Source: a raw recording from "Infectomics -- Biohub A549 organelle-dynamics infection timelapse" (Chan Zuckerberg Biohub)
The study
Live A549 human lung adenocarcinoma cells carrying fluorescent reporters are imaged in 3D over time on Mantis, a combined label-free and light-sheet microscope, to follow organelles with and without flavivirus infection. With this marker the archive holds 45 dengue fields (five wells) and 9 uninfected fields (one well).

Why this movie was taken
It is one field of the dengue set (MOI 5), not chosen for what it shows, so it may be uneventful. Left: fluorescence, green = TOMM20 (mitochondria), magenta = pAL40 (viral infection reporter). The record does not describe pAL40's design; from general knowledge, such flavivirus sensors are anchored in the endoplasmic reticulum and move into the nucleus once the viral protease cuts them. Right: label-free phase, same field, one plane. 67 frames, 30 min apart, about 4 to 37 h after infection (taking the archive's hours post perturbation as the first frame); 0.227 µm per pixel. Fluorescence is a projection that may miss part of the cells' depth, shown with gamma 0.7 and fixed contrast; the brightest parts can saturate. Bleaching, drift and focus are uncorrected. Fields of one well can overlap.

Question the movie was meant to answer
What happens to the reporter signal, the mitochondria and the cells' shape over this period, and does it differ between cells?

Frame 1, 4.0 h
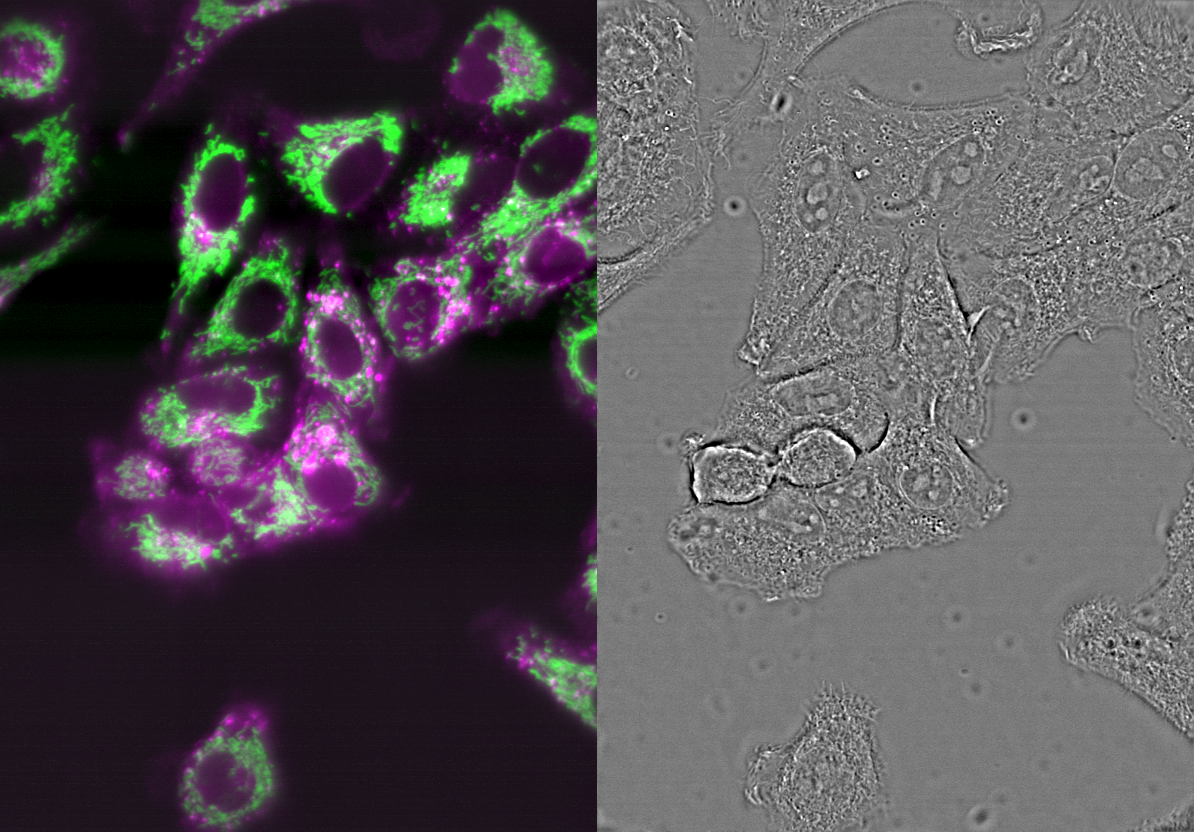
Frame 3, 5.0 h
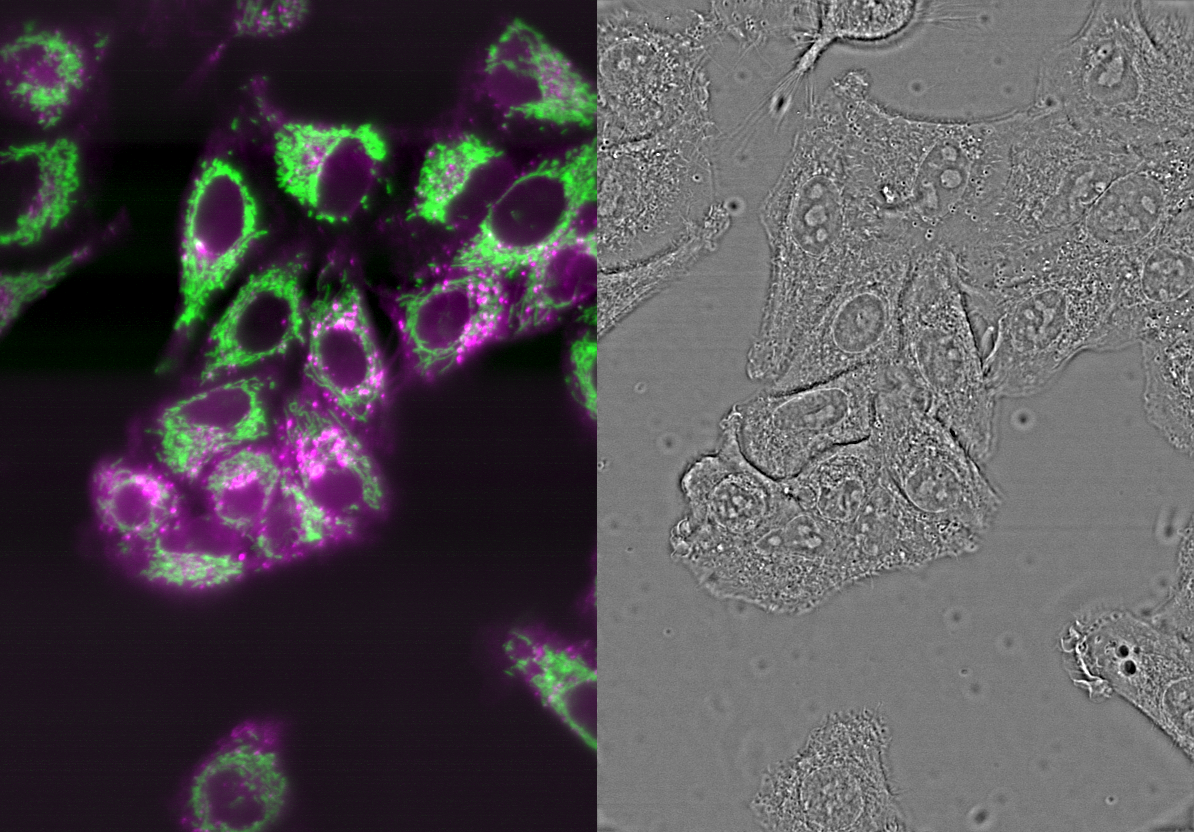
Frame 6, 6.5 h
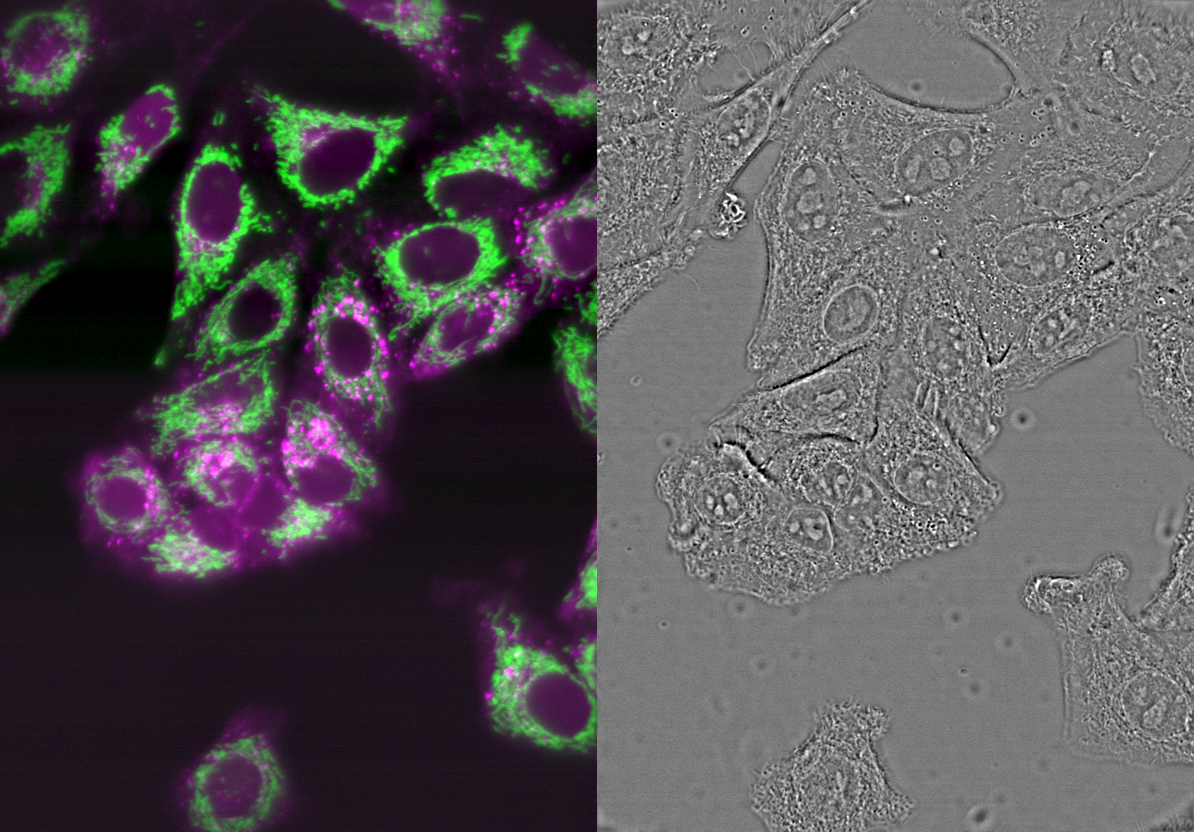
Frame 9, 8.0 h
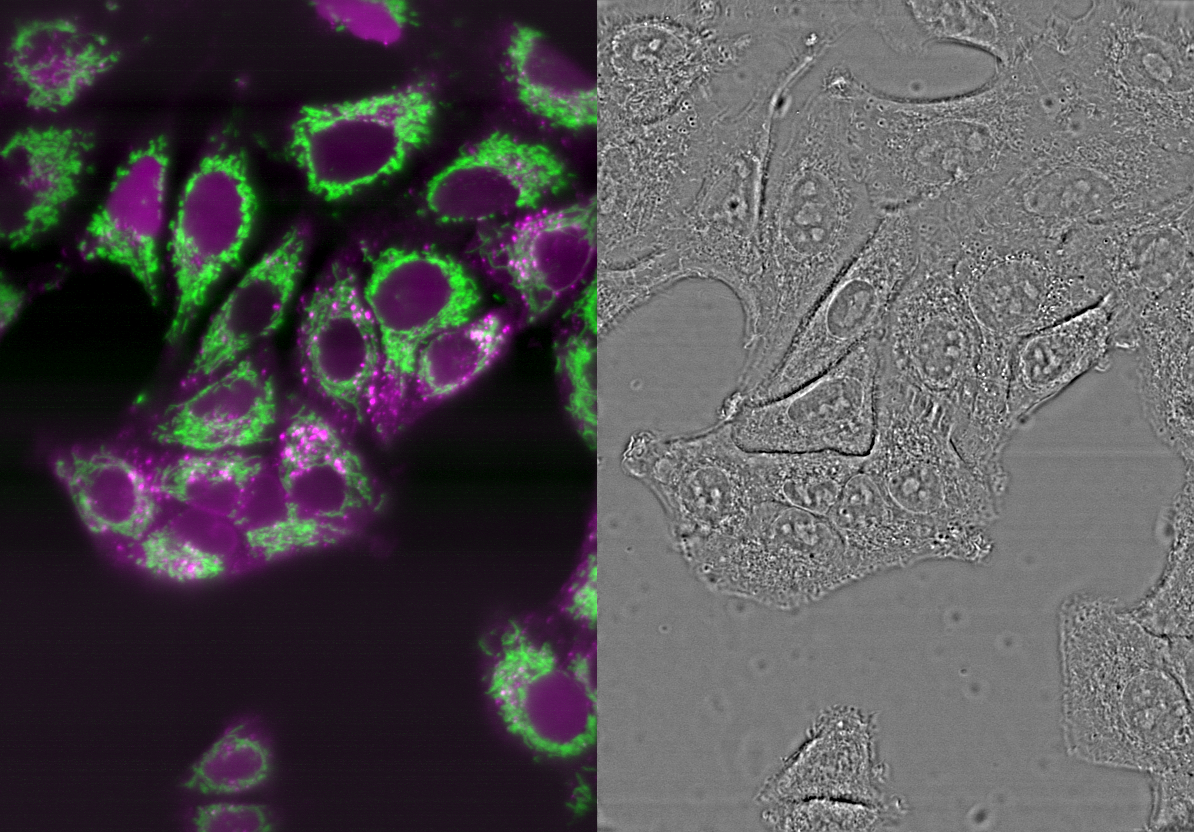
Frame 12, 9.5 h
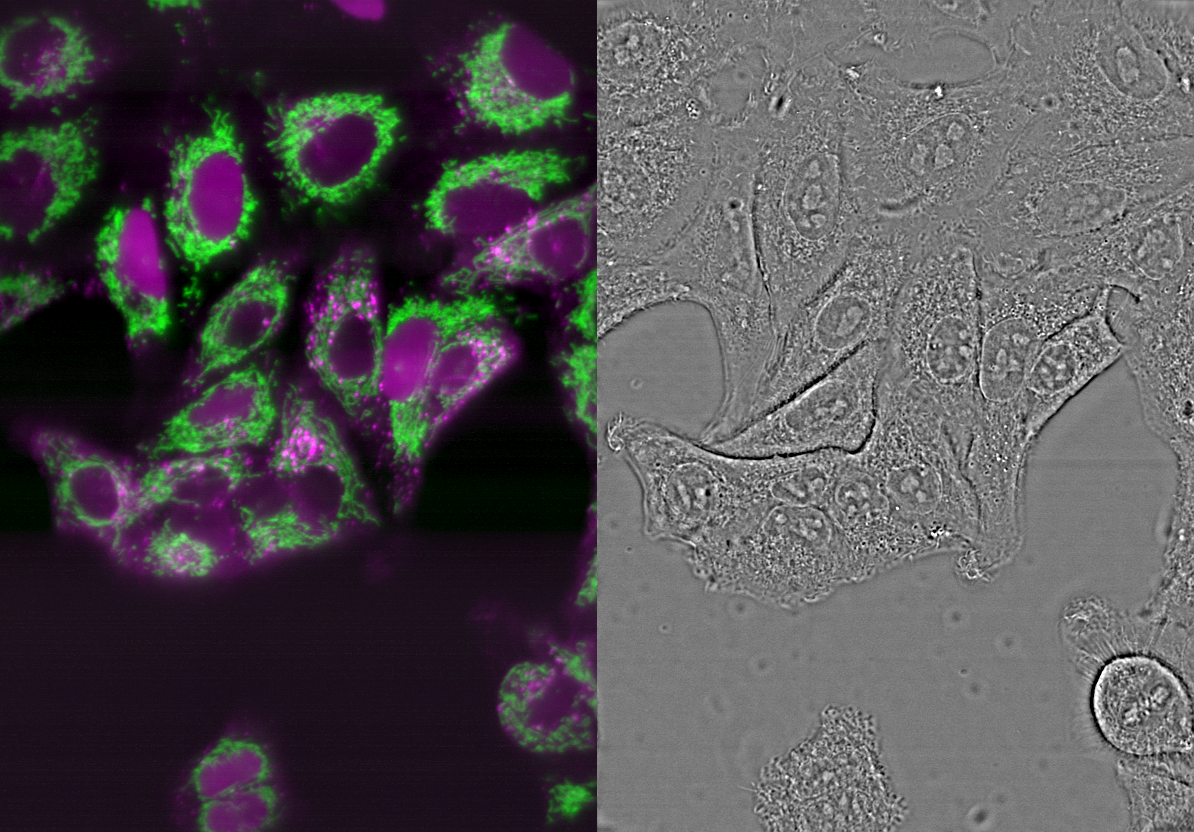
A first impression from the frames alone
Reporter state at 4 h seems to sort cells into early moderate, late very bright, or never positive. Seen: the first positive nuclei (6 to 11 h) are mostly in cells with dense TOMM20 and few pAL40 puncta. Punctum-rich or hazy cells turn positive later (about 12 to 18 h: narrow cell, the punctate cell beside it, left-edge cell, upper-right punctate cell), and several then exceed the early cells, while two stay dark. The notes say puncta do not predict signal; they may predict timing and final level instead. Inference: a large uncleaved sensor pool could be a bigger reservoir, could act as decoy substrate for the viral protease, or could mark a cell state that slows infection.

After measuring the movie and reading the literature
Sensor-rich cells often end brighter; delay not repeated
Among 43 dengue-infected lung cells in four wells, those starting with more infection sensor tended to end with brighter nuclei, but the later switch-on that sensor-rich cells showed in one field did not repeat in the other three wells.

No virus readout, calibrated cell volume or change of sensor level is available, so the proposed mechanisms (decoy, reservoir, slow-infection state) are untested. What can be tested is whether sensor at 4 h relates to when and how strongly a nucleus turns positive.

In this field the reader's contrast exists. Four sensor-rich cells (E,F,G,K) crossed a nuclear-to-cytoplasmic ratio at 11.5-15 h, six sensor-poor upper cells at 8-11 h, and the four ended brighter. Sensor-rich J and L stayed dark. But these groups were picked after the outcome, half-rise times overlap, and time to rise above the cell's own minimum does not differ (p=0.11). Across all 15 positive cells the onset correlation is 0.45 (p=0.095), and it depends on one late cell, N, and on the early frame used.

In three other dengue wells the delay is absent: rho 0.17 for onset (27 cells) and 0.04 for half-rise (26 cells). High-pool cells were late in 7 of 13 cases, low-pool cells in 6 of 14. Two very sensor-rich cells, B2 a and B4 h, were early.

Brightness repeats better. Over 43 positive cells in four wells, starting sensor and nuclear plateau correlate within movies (r=0.54, p=0.0008), also in undivided cells. The rule is loose: 13 of 20 high-pool cells exceed their movie's median plateau, against 7 of 23 low-pool cells, and neither split is significant by itself. A4 alone shows nothing.

Supply is the simplest reading, since cytoplasmic signal falls as the nucleus fills. Yet nuclear area times intensity follows the pool only weakly (others 0.22, p=0.27; main 0.50, p=0.06), and small nuclei are brighter. The images are projections, so thick compact cells could raise both readings; clipping compresses the brightest cells; piled cells blur the 4 h measure. Partialling out area leaves the correlation (0.46), so geometry is probably not the whole story, but cannot be removed.

Decoy inhibition is not supported: never-positive cells did not start with larger pools (6 vs 43, p=1.0), though J, L and A4 b did start high. Fading puncta are not evidence of cleavage, because two uninfected fields lost 42-48% of red signal and 50-72% of puncta signal between 4 and 18.5 h. Row bands are too small to make the contrast, and no uninfected frame sampled had positive nuclei.

The record has no paper. The nearest paper opened, PMC9640912, reports nuclear entry from about 8 h with a similar reporter; the passages read do not address starting level. Practically, nuclear brightness should not be read as amount of infection without allowing for starting sensor.

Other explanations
1. Decoy substrate slows protease or virus (about 0.05). For: E,F,G,K late, J and L dark. Against: 0 of 3 other wells; early sensor-rich a (B2) and h (B4); never-positive cells do not have bigger pools (6 vs 43, p=1.0): three large (0.46, 0.40, 0.30), three small to moderate (0.04, 0.07, 0.18). A modest delay is not excluded (CI to 0.57).
2. Cell state or neighbourhood delays infection here (about 0.15). For: pool and TOMM20 inversely related (within-movie r=-0.40, p=0.006); late cells also low in TOMM20. Against: TOMM20 vs onset not significant in either set; in the main movie onset does not follow position (x -0.09, y -0.01) or distance to the nearest tracked cells (-0.14). In the other wells onset follows x position (0.43, p=0.024, one of several tests, unexplained).
3. Chance in a group picked after outcome (about 0.4 for timing). 4 vs 6 cells, depends on frame and on cell N. But the difference between main (without N) and other wells is z=1.5 for onset and 2.2 for half-rise, so a field difference is possible.
4. Detection effect: bright hazy cytoplasm delays a ratio-based onset. For: group difference lost with rise above minimum (p=0.11); onset unrelated to the pool just before onset (main -0.07, others -0.19), though that comparison is itself affected by cleavage having begun. Contributes.
5. Thickness, projection, focus, bleaching. Compact thick cells could read brighter in both cytoplasm and nucleus. For: integrated signal weak, small nuclei brighter. J falls 0.48 to 0.17 by 9.5 h without nuclear gain; uninfected fields lose 42-48% of red and 50-72% of puncta signal from 4 to 18.5 h. Against: plateau still follows pool after partialling area.
6. J and L were simply not productively infected. Fits; indistinguishable from a blocked or silent sensor.

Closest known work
Nearest opened: PMC9640912 (passages), FlavER, an ER-anchored NLS reporter cut by dengue NS2B3 in U2OS cells; nuclear signal from about 8 h, rising; scored per cell as reporter/ER ratio inside the nucleus. Same design idea and timing. Differs: U2OS, ER marker; passages read do not relate starting sensor to onset or plateau.
PMC12336820 (passages opened): related reporters, onset about 12 h; cleavage motif changes timing, compared within the same cells. Passages read do not sort cells by expression.
Search openings only: PMC5826272, cell-to-cell heterogeneity in dengue RNA; PMC5676043, host proteins at infection correlating with start of herpes simplex gene expression; PMC5697845, dengue NS3-activity biosensor.
PMC7039541: tried, not available.
Left as new: only the per-cell measurement, in 43 cells, that starting sensor relates to nuclear level but not reproducibly to onset; expected for a substrate-limited reporter.

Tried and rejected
Random-forest nucleus segmentation: too leaky in early frames; replaced by hand keypoints, which can be wrong in the piled lower cells before about 9 h. Absolute-threshold onset: triggered at the start by haze (K, L), so not used. Position and neighbour distance as explanation of the main-movie delay: no relation. Division as explanation of plateau: correlation holds in undivided cells (main 0.64, p=0.048; others 0.70, p=0.004). Sister effects and multiple testing were not modelled. A3 was not opened (movie limit).

